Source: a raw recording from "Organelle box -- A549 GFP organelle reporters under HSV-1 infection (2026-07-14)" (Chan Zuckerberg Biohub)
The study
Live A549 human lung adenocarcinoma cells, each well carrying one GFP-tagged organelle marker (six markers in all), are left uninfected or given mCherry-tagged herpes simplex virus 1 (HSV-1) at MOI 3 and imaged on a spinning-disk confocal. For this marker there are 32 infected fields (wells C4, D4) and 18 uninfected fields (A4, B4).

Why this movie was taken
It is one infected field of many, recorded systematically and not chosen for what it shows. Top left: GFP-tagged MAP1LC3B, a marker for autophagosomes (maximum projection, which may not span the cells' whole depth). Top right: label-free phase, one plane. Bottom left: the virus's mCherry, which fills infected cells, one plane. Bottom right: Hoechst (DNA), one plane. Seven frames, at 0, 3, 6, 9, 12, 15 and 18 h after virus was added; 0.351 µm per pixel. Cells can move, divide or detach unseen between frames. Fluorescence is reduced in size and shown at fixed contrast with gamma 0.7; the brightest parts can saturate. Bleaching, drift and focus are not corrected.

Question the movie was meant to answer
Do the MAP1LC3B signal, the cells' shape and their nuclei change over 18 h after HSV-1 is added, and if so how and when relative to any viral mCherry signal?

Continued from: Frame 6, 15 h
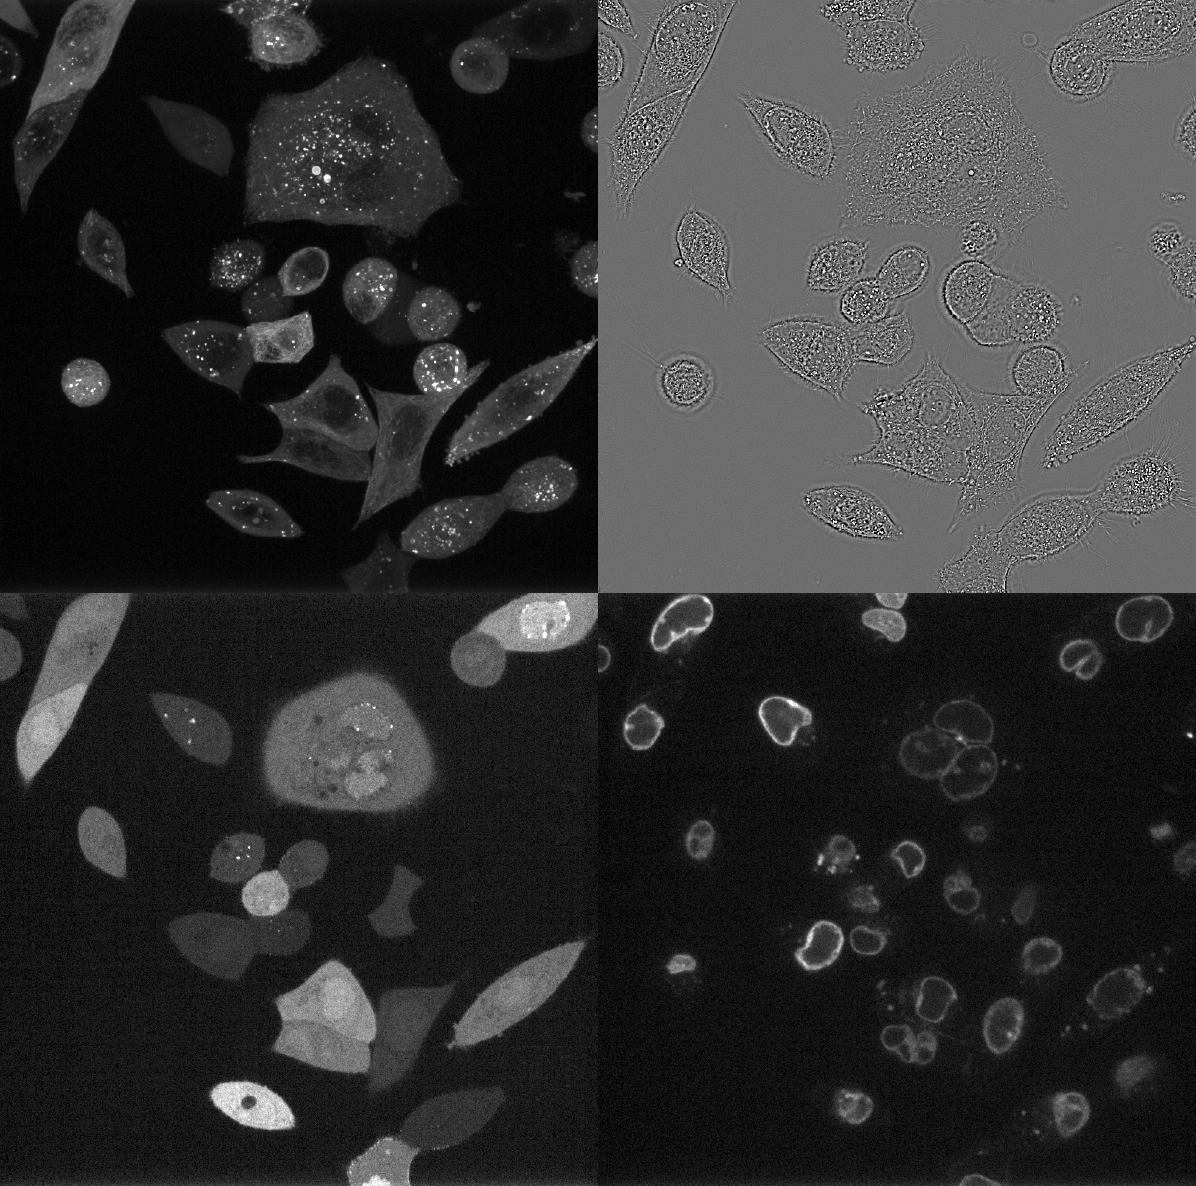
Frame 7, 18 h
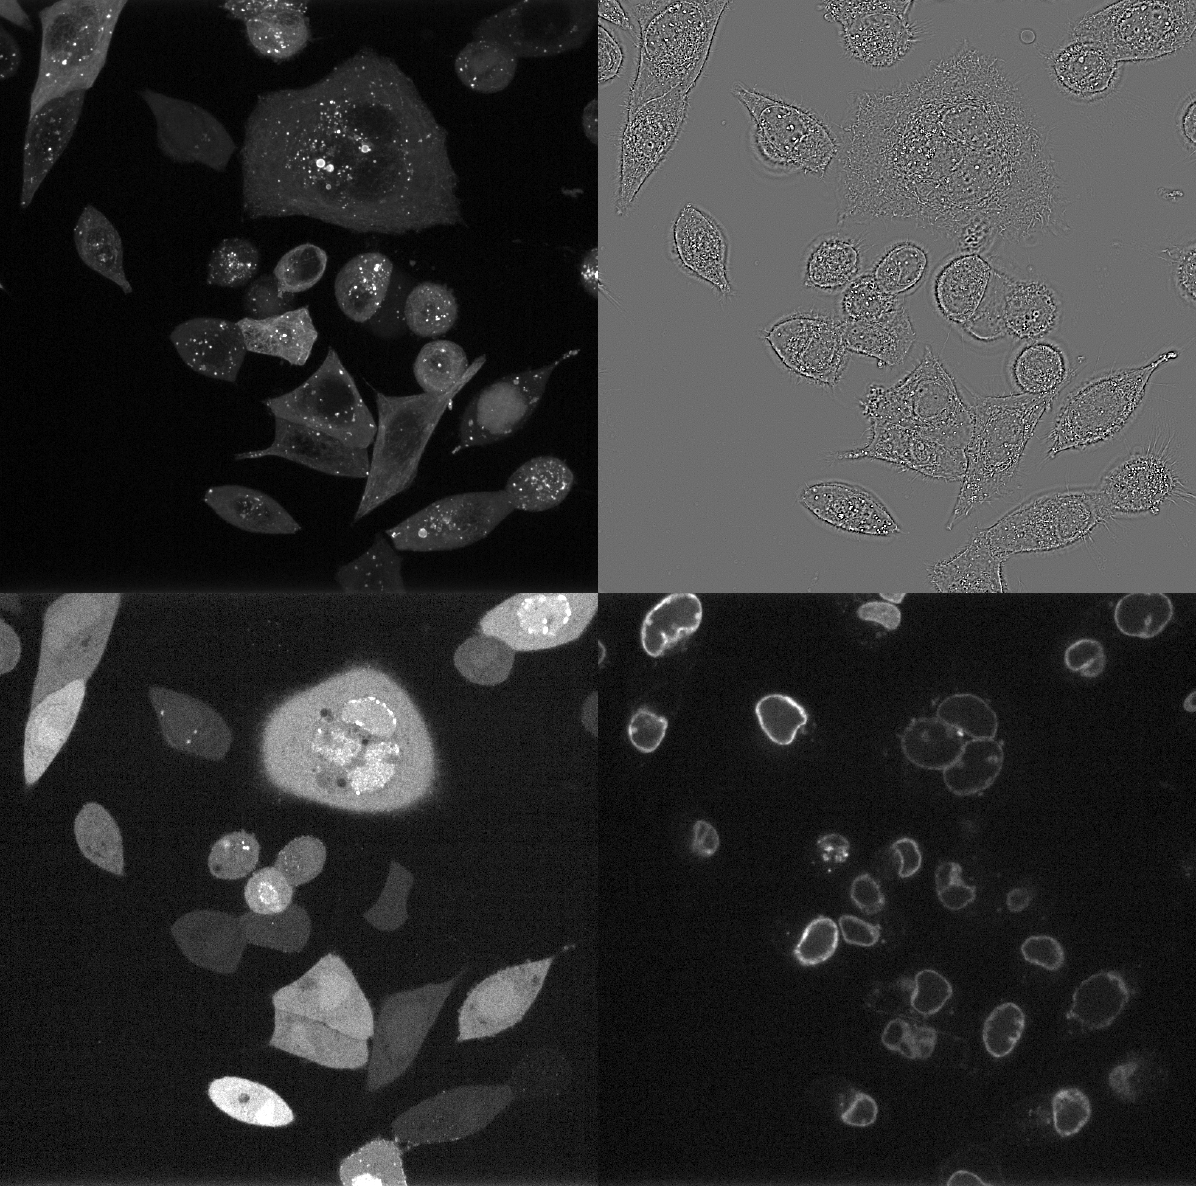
Infection advances to its late stage while most cells stay intact and attached. In the giant cell, mCherry brightens further and fills all three hollow nuclei, with bright beads now lining much of the rim of the nucleus that joined at 12 h. Replication or assembly sites meeting the nuclear envelope could explain this, but the tagged protein is not named. Its small puncta now thin out, while larger LC3 bodies, including a ring, persist beside the nuclei. A small cell in the rounded trio shifts from even mCherry to nuclear enrichment, so the granular-to-whole-cell sequence has no fixed direction, although the plane missed much of its nucleus at 15 h.

The large lens-shaped cell at right retracts into a thin tail, and its diffuse LC3 inverts: dimmer over the nucleus than in the cytoplasm at 15 h, it is now about four times brighter there. The nuclear signal itself rose, so cytoplasmic thinning alone is not enough; nuclear import or retention, a leaky envelope or a thickened nuclear region could contribute.

The lower-centre positive pair gains small LC3 puncta, so restraint or clearance is not lasting there. The rounded cell above loses most puncta without clear mCherry, though its nucleus is now hollow. The lower-right cell that rounded earlier now shows faint mCherry, placing its rounding before detectable reporter. The mCherry-negative round cell at left is gone, fitting loose attachment.

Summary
GFP-LC3B reports a standing stock of autophagosomes set by formation and clearance, while mCherry reports late enough in infection to trail entry and often the first nuclear changes. At 0 h the cells were mostly spread, with diffuse LC3, scattered puncta and largely filled nuclei. One spindle cell showed clear mCherry at 3 h, about seven cells at 6 h and a dozen at 9 h; by 18 h most were positive at very different levels. Chromatin moved from filled nuclei to rims with strands, then to smooth hollow shells, probably displaced by growing viral replication compartments. The island broke apart by 6 h into retracted, spindle-shaped or rounded cells, some of which re-spread. LC3 puncta enlarged or multiplied in several cells before clear mCherry, fell in several as it appeared, then returned in some. The giant cell shrank to half its area by 9 h, probably fused with a rounded neighbour by 12 h as it turned positive, then re-spread and concentrated mCherry over three nuclei by 15 to 18 h. Most cells stayed attached.

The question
All three features change. Nuclear remodelling is the most consistent: it accompanies mCherry in most positive cells and precedes it in some, as in the left-edge pair (6 to 9 h) and a central round cell still mCherry-negative at 18 h. The order is not fixed: the triangular cell shows mCherry at 12 h and hollows only afterwards. Retraction is widespread by 6 h, mostly before detectable mCherry, and is partly reversible. LC3 puncta follow no single course: the lower-centre pair loses them (6 to 9 h) and regains some by 18 h, while the first spindle cell keeps its own. Three uninfected fields keep spreading, with dividing cells in view, and show neither widespread rounding nor hollow nuclei; their share of cell area in puncta stays flat or falls, while here it roughly doubles by 9 h. Infection is therefore a likelier cause than handling, although one infected field in another well shows no such rise in puncta. Puncta number cannot separate formation from clearance, and three-hour gaps blur the order of events.

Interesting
1. In the lens-shaped cell at right, diffuse LC3 goes from dimmer over the nucleus at 15 h to about four times brighter there at 18 h as the cell retracts. A cell in another infected well does the same while retracting. LC3 could be imported, retained or leaking through a damaged envelope, or a thicker nuclear region could dominate the projection. The change is clear, its cause uncertain; a few uninfected flat cells also hold more LC3 in the nucleus. Confocal stacks with a nuclear-import reporter and a free-GFP control would test it.

2. Between 9 and 12 h a rounded neighbour vanishes as the giant cell gains a third, already hollow nucleus and its first mCherry. Cell fusion is the simplest reading, and could have brought in a more advanced infection; fusion is rare with wild-type HSV-1 (PMC5962101). I am fairly confident, but the merger was not caught. Faster imaging, membrane labelling and mixing cells of two colours would test it.

3. At 6 h, before mCherry, the giant cell forms large LC3 rings, one around a Hoechst-bright body; a Hoechst-bright body with an LC3 ring still sits between its nuclei at 18 h. This may be LC3 on engulfed debris or an autolysosome; confidence is low. Large LC3 bodies are several times scarcer in the uninfected fields. Lysosomal staining, electron microscopy and loss of ATG16L1's WD40 domain would distinguish these.

